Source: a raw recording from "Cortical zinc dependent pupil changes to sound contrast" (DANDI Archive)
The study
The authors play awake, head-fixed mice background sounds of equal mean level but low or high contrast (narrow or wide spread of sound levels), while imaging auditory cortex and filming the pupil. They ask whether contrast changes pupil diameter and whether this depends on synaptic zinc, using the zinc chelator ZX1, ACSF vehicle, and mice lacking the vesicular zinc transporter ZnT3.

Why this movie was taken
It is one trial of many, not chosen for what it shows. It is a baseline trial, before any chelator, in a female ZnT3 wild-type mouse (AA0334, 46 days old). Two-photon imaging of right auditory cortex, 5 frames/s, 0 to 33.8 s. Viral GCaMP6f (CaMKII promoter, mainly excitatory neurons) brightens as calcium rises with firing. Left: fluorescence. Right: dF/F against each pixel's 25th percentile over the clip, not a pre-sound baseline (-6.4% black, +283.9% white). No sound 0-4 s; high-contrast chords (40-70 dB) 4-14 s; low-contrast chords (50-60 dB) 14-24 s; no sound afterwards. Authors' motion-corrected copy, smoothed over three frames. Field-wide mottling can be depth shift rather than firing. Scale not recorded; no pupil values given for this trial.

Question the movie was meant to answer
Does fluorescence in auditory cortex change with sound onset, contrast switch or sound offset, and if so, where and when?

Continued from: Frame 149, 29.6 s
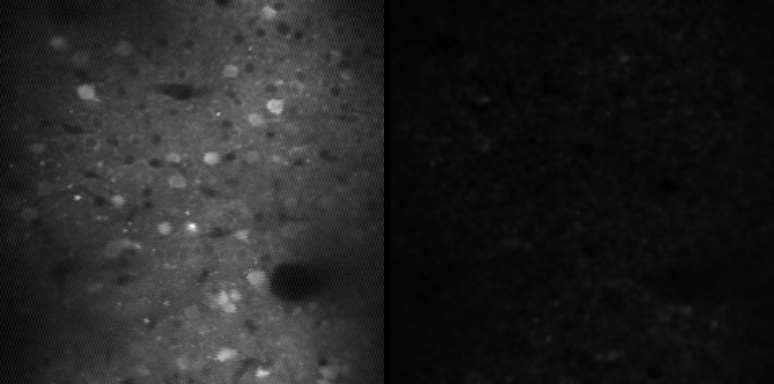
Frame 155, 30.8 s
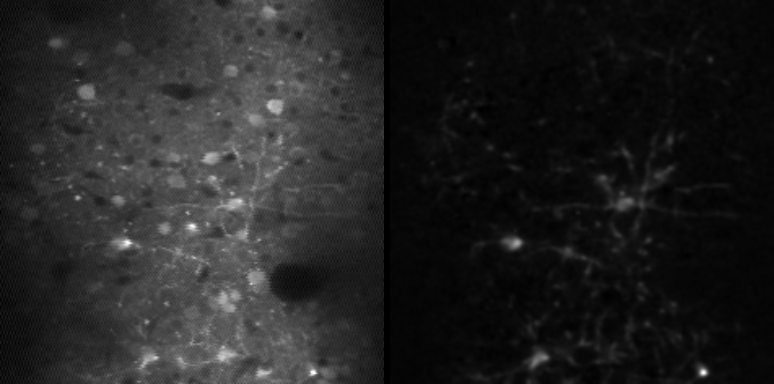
The cortex shows its clearest coordinated activation in this trial, more than 6 s after sound offset, in two steps. First the diffuse neuropil signal keeps rising until 30.0 s, about 15% above its level at 28.8 s. Cell outlines do not move, and pale somata gain proportionally only about half as much as the neuropil around them, so neither a depth shift nor a uniform change in brightness fits well; synaptic input filling many fine axons and dendrites is a better guess.

Then, as the diffuse signal begins to fall, single neurons fire. A lower-left soma begins to brighten at 30.2 s and is clear by 30.4 s, with a branching process glowing beside it. A central neuron and long radiating dendrites follow by 30.6 s and strengthen by 30.8 s, while many short neurites light up near the lower edge and fainter ones in the upper cortex. The vessels and most pale somata keep their outlines, so calcium entry is likelier than a large depth shift, though movement could contribute. Shared input probably drives spikes that invade the dendrites; astrocytic calcium usually rises more slowly. Delayed offset drive cannot be excluded, but a spontaneous or arousal-related event seems likelier.

This weakens my earlier use of newly visible processes as evidence of drift.

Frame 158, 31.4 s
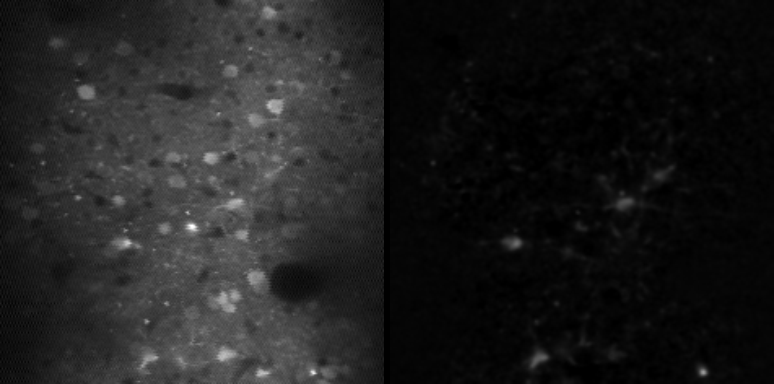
The coordinated event subsides: calcium falls across the active neurons, and the thinnest dendrites lose it fastest. Their signal holds from 30.8 to 31.0 s, dims by 31.2 s, and by 31.4 s is a little over half its peak, with the longest side branches nearly gone. The central soma, the lower-left soma and a thicker upper-right process dim less, the somata keeping roughly two-thirds to three-quarters of their peaks. Thin dendrites have more membrane per volume, so they can extrude calcium faster, and a brief shared burst of spikes would leave this sequence. The branches fade in place while the vessel and pale somata keep their outlines, which favours clearance, although thin processes are also the first lost in a small depth shift. The diffuse neuropil signal also returns almost to its level before the event, so the whole episode ends, not just the spiking of a few cells.

Several branches meet just beside the central soma rather than on it, so my earlier assignment of all of them to that neuron was too firm; some may belong to an out-of-focus neighbour. A small curved spot below and left of that soma brightens slightly from 31.2 s, apart from the general decline.

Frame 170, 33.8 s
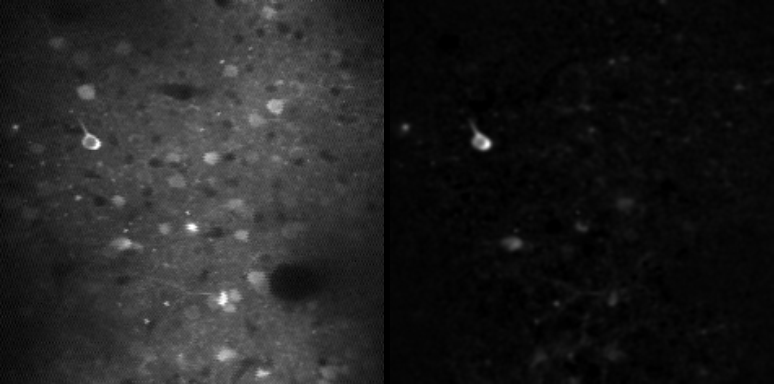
One excitatory neuron fires strongly in the late silence, more than 9 s after sound offset, so it is unlikely to be an offset response. Its soma, below the upper-left pale soma, is not distinct at 33.0 s but by 33.2-33.4 s is a bright rim around a darker nucleus with a proximal process, probably a dendrite, and it is brightest at 33.6-33.8 s. Calcium entry during a spike burst fits, because the pale soma above keeps its outline. The cell's low resting fluorescence exaggerates its dF/F.

Before this, the coordinated event finishes decaying: dendrites vanish by about 32.2 s, while the lower-edge soma fades but is still faintly visible at 33.0 s. The central soma fades slowly throughout, while the lower-left one brightens slightly again. Another shared burst may be starting: the neuropil climbs from 31.8 to 33.4 s, then by 33.8 s a soma in the cluster beside the vessel, a thin process and a small soma at the far left edge brighten too.

Across this single trial, onset, switch and offset bring only sparse candidate activations. The one large field-wide change near a transition is a fall after onset, which coincides with movement in depth, while the clearest coordinated activity comes in silence.

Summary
Excitatory neurons in auditory cortex fire sparsely here, and GCaMP6f reports the calcium that their spikes admit. During the opening silence (0-4 s) a few neurons were already active, the neuropil brightened, most strongly in the lower cortex (0.8-1.4 s), and the imaged plane shifted, so some cells and branches changed through focus. Around 3.8-4.6 s, near the onset of high-contrast chords, several somata brightened. At the same moment the plane jumped and field-wide fluorescence fell by about a fifth (4.0-5.2 s). Two of the somata faded by about 5.0-7.6 s, while the previously active cells declined more slowly. Scattered neurons fired later. One central soma brightened near 8.4 s, again near the switch to low contrast (14.2-15.0 s) and weakly near offset (23.8-24.2 s). A lower-edge neuron and its probable dendrite fired at 20.8 s, and one soma near offset (24.0-24.6 s). The field was quietest near 28.8 s. The neuropil then rose about 15% by 30.0 s, somata and long neurites lit up together at 30.2-31.0 s, and the thin dendrites lost most of their signal by 32 s. Another neuron fired strongly at 33.2-33.8 s.

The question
The movie answers this only partly. At sound onset fluorescence changed across the field, but downward, and the fall (4.0-5.2 s) coincided with the largest depth shift of the trial, so it cannot be separated into movement, arousal or sound. No field-wide rise followed onset. The contrast switch brought a change of only 2-3%, within ordinary wandering. Near offset the neuropil rose about 4% to 24.2 s, but from 23.6 s, before the sound stopped. Each transition also has sparse candidates: the upper cell and the cell below the central dark gap at onset, the central soma at the switch, and one soma below the vessel at offset. The switch candidate is weakened because the same soma also fired near 8.4 s. Onset cells are uncertain because outlines changed with depth and smoothing blurs timing. Comparable or larger events occurred away from transitions (20.8, 29.2-31.0, 33.2-33.8 s), so one trial cannot separate evoked from spontaneous firing, or show contrast or zinc dependence. Weak responses could be missed.

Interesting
1. In silence, a diffuse neuropil rise without visible depth shift (29.2-30.0 s) came before somata and neurites lit up together (30.2-31.0 s). Shared synaptic input or an arousal change could drive both. I am moderately sure the second step is neural activity, less sure of the first, and unsure of the cause. Aligning such events to pupil and movement across trials, with a calcium-independent second label to track depth and brightness, would test it.

2. Some neurons stayed bright for many seconds: the upper neuron until about 9 s, and the flattened upper-left one from 8.4 to about 24.4 s. This suggests repeated firing or slow calcium clearance, although drift and high indicator expression could contribute. My confidence is moderate to low. Cell-attached recording during imaging, plus repeated depth stacks, could separate these.

3. A neuron nearly invisible at rest became a bright rim with a proximal process at 33.2-33.8 s. Low resting calcium or low expression may hide rarely active cells from fluorescence-based selection. I am fairly sure it fired, but less sure why it was dim. A co-expressed red nuclear marker would count such hidden cells.

